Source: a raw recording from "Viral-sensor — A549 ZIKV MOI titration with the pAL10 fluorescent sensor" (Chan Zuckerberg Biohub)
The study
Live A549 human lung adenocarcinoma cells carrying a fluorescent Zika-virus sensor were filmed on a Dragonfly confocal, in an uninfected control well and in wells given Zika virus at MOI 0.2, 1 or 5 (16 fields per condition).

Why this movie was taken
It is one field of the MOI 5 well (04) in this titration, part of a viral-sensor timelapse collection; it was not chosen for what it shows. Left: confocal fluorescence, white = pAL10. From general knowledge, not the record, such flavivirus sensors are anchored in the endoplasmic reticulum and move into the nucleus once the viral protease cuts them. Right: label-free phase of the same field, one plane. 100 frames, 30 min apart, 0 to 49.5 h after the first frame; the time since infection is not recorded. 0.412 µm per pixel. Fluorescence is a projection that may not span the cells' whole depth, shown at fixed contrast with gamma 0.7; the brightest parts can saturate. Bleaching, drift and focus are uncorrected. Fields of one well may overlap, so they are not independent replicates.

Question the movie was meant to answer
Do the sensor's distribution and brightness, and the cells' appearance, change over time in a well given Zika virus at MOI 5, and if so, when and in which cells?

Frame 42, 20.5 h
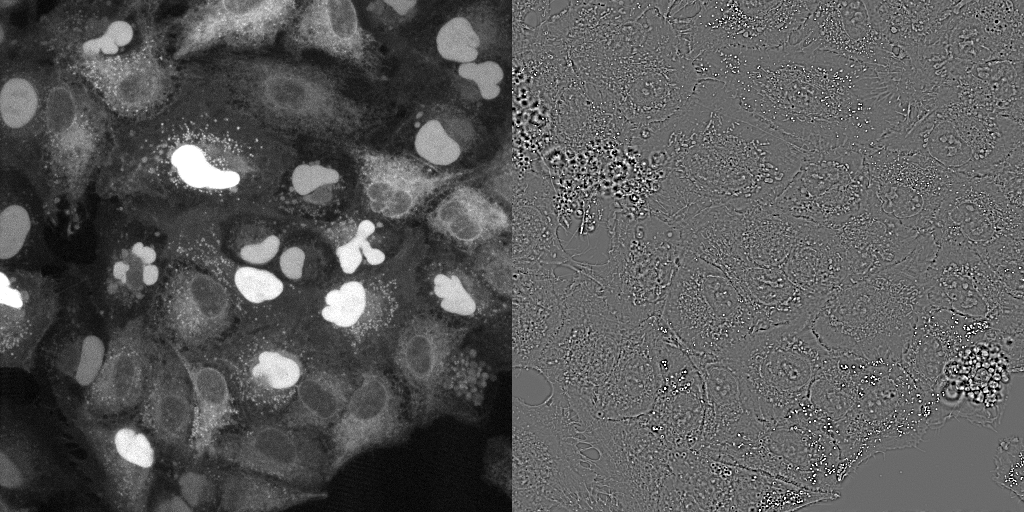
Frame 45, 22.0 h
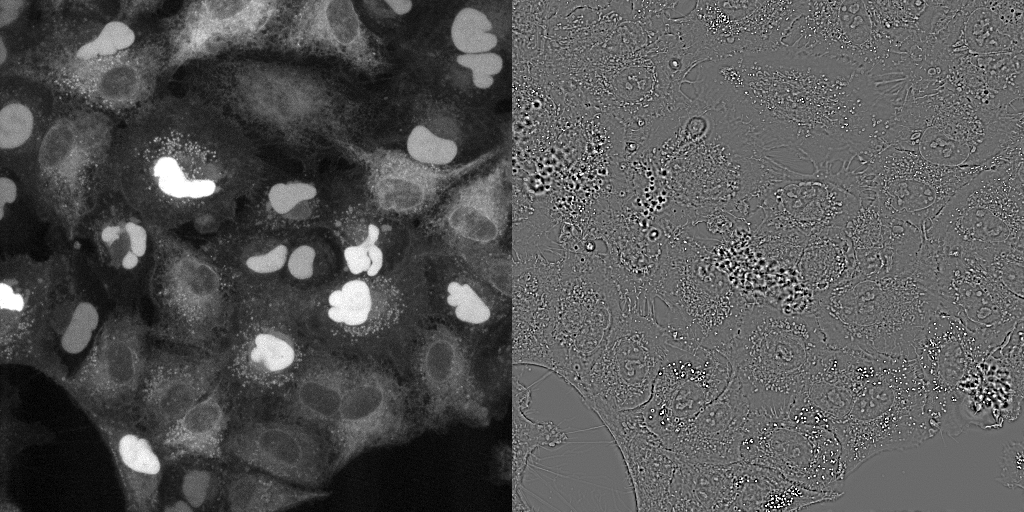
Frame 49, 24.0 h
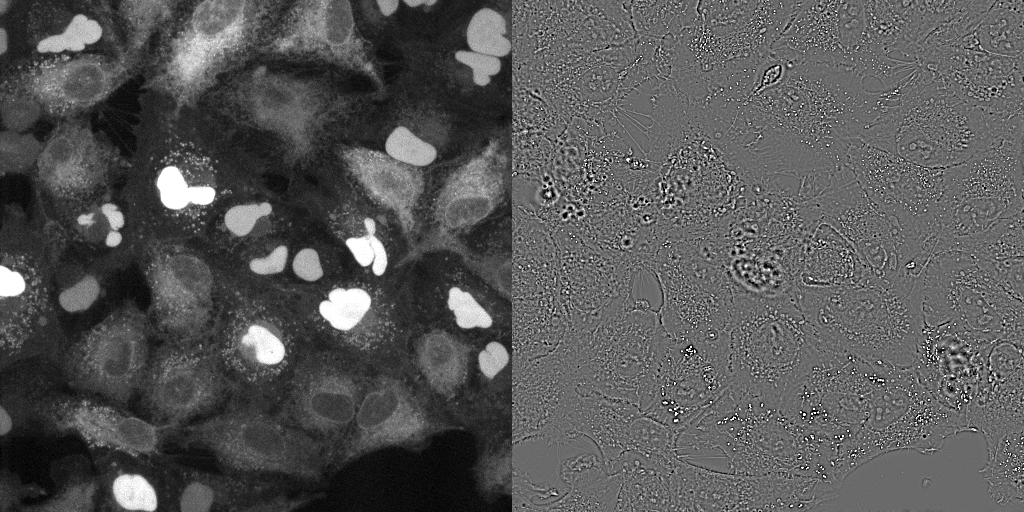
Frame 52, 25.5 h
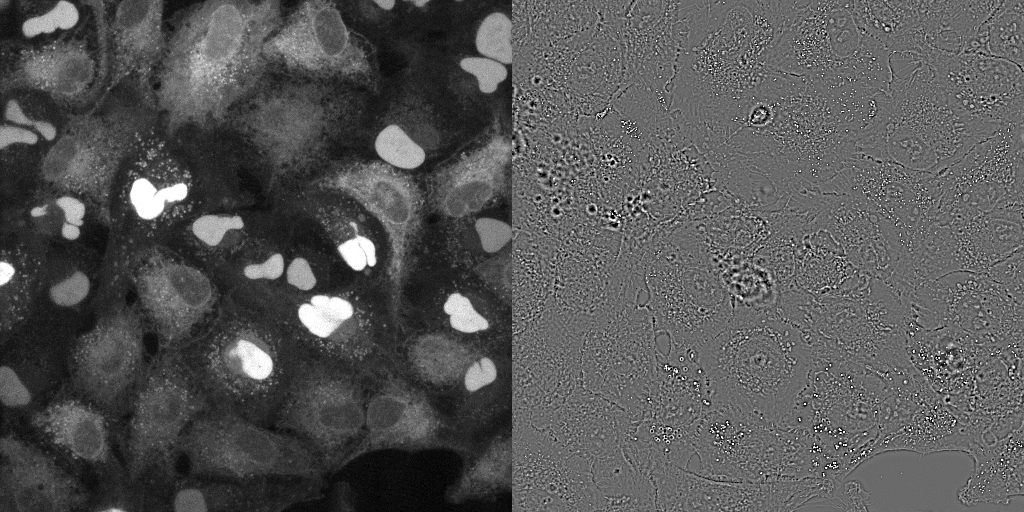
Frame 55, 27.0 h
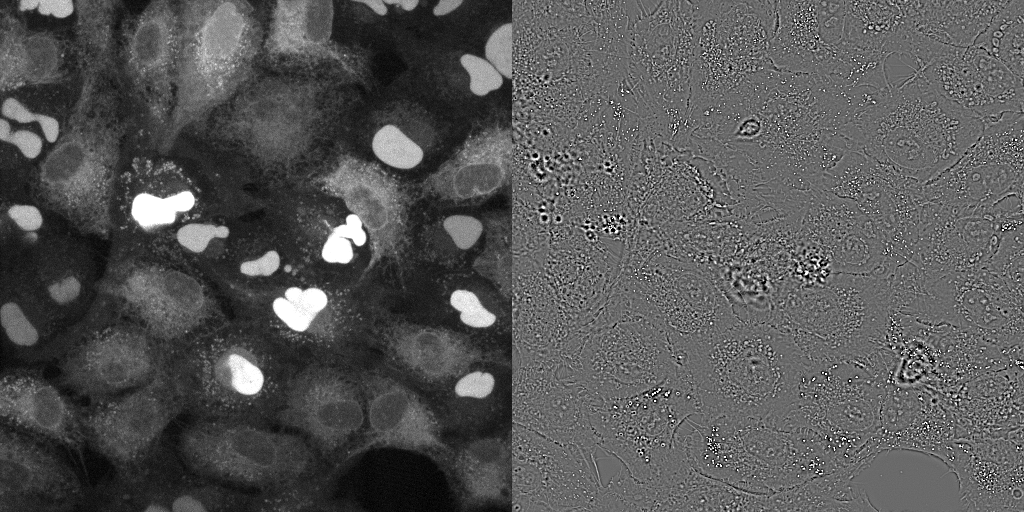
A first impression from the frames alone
Deformed, sensor-filled nuclei round out and seem to swell in the hours before their cells collapse. Frames: the multilobed nucleus is a horseshoe at 36.5 h and a filled, smooth bean by 40.5 h. The oval nucleus grows from small and round near 33.5 h to large and smooth by 42 h. The third nucleus looks fuller at 42.5 h. The first two cells collapse at 42.5 h and the third at 43 h. The domain notching the multilobed nucleus also shrinks to a faint rimmed patch by 40.5-41 h. The central cell that died at 21.5 h had likewise lost its notch from 20 h. Inference: loss of the indenting force, nuclear swelling from osmotic failure, or weakening of the lamina could be a pre-death stage visible hours before blebbing. The notes treat each rounding separately. Counterexample: the sister lost at 31 h was still notched at 30 h. Saturation can also make a nucleus look larger.

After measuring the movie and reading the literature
Nuclei do not generally swell before death
Three neighbouring nuclei in a Zika-infected culture grew for a few hours before their cells collapsed together, but in 22 deaths that could be measured dying nuclei did not grow or round more than survivors over the last 4 hours, and part of one nucleus's apparent filling was a focus flicker.

The claim needs unsaturated stacks, nuclear volume and markers of lamina and death; none is available, so every mechanism here is untested. What could be tested, projected area and solidity before death against survivors, came out against a general stage.

Zika-infected A549 cells with a cleaved sensor carry a bright, often deformed nucleus, commonly with a pale domain beside it. In 3 of 3 pictured nuclei the projected area rises before collapse at f86-88. The oval one is clearest: 752-861 px at f69-72, 1684 at f85, seen at cut-offs 140 and 250 alike. Two nearby survivors did not grow. But growth starts from a trough: over 26 h the oval nucleus gains about 11%, and the third only regains its f53-58 size. The oval was not rounding, its solidity being 0.96-0.98.

The horseshoe becoming a filled bean is largely focus. The hole is open in f74, closed in f75, open in f76 and f78, and open again in f84, an hour before death. It opens when the field darkens (Spearman -0.65 to -0.75). Against a pure artefact, odd frames alone still show a 29% rise, ending above earlier sizes. The central nucleus lost at 21.5 h had only a brief dip at f40.

I tracked bright nuclei in four MOI 5 fields, picked 25 collapses by eye and compared them with survivors in the same frames. Dying nuclei changed by x0.93 over 2 h (n=23) and over 4 h (n=22); survivors by x0.98 and x0.96 (p=0.62, 0.92). At 7 h the medians are x1.03 (n=17) and x0.92 (p=0.13); at 10 h x1.02 (n=12) and x0.93 (p=1.00). Solidity did not differ. Against my reading, rises above 10% were commoner among deaths at every gap (41% against 20% at 7 h). Rises above 20% at 7 h occurred in 6 of 17 deaths, but 3 of 14 without the three neighbours, against 17% of survivor windows. A swelling minority is therefore not excluded.

Projection and alternating focus could produce much of the notch filling and cannot separate flattening from swelling; they are unlikely to make the oval's doubling. Hand-picked deaths, non-independent windows, saturation and possibly overlapping fields limit all counts to these four fields.

No paper comes with the record. The nearest one opened reports chromatin condensation before membrane permeabilisation in other viruses (PMC8310316). What is left as new is at most one local cluster of growing nuclei, of unknown cause.

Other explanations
1. Focus/projection flicker plus saturation: shown for the multilobed notch; leaves a +29% odd-frame rise unexplained and does not explain the oval. About 90% as a contributor to the former, below 10% for the oval.
2. Flattening, spreading or rotation (area without volume): fits oval and third nuclei regaining earlier areas; untested without z-stacks. About 50% for the oval.
3. Brightness pushing clipped outlines outward: small, as cut-offs 140 and 250 move together. About 15% as main cause.
4. G2 growth or pre-mitotic rounding: 1 nucleus (other4 track 12), notched at f49, is smooth by f57-61 and then by eye divides, so rounding is not specific to death. But its solidity was already 0.97-0.98, and 3 of 3 mitosis-like cases showed no area rise over 4 h (x0.91-0.96), which speaks against this for the growth. About 10%.
5. Osmotic swelling, lamina weakening or loss of an indenting force: not excluded in the oval and third nuclei; no marker or volume. About 20%.

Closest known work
Nearest opened: PMC8310316 (passages read): live single-cell viral cytopathic effect; chromatin condensation inferred to precede membrane permeabilisation (VSV, YFV, HSV). Same: nuclear change before death. Differs: condensation not swelling, DNA dyes, no Zika in the passages.
PMC9640912 (passages read): FlavER, ER-anchored reporter released to the nucleus by flavivirus protease, tested with DENV and ZIKV proteases; same kind of sensor; passages returned concern cleavage and translocation.
PMC12336820 (passage read): live cleavage reporters in DENV-infected U2OS cells; no nuclear shape in the passage returned.
PMC10754076 (opened, nuclear-shape terms gave no match; abstract): perinuclear main replication compartment, a candidate for the pale domain; not about death.
PMC13517270 (passages read): ZIKV replication compartment is a toroid adjacent to the nucleus; only adjacency passages returned.
PMC11393741, PMC3513597 (abstracts only): cell swelling in oncosis, general precedent.
Left as new: at most the growth of three neighbouring nuclei in one field, cause unknown.

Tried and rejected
Fixed-threshold areas were replaced by per-nucleus half-height outlines because dim nuclei sit near the cut-off. Automatic track ends were not accepted as deaths: linking failures, edge exits and mitosis-like sensor release (other4 tracks 0 and 12, other3 track 5) were removed by eye; this choice was not blinded. The phase panel was viewed for an independent nuclear outline; none could be drawn reliably. The MOI 1 movie could not be used (black in 16 frames viewed; phase contrast near zero in 4 of 5 sampled frames). Control outlines were not individually inspected; some area ratios above 3 are probably merging or linking errors, so the survivor fraction above 20% may be inflated. Pale-domain shrinkage was judged by eye only.

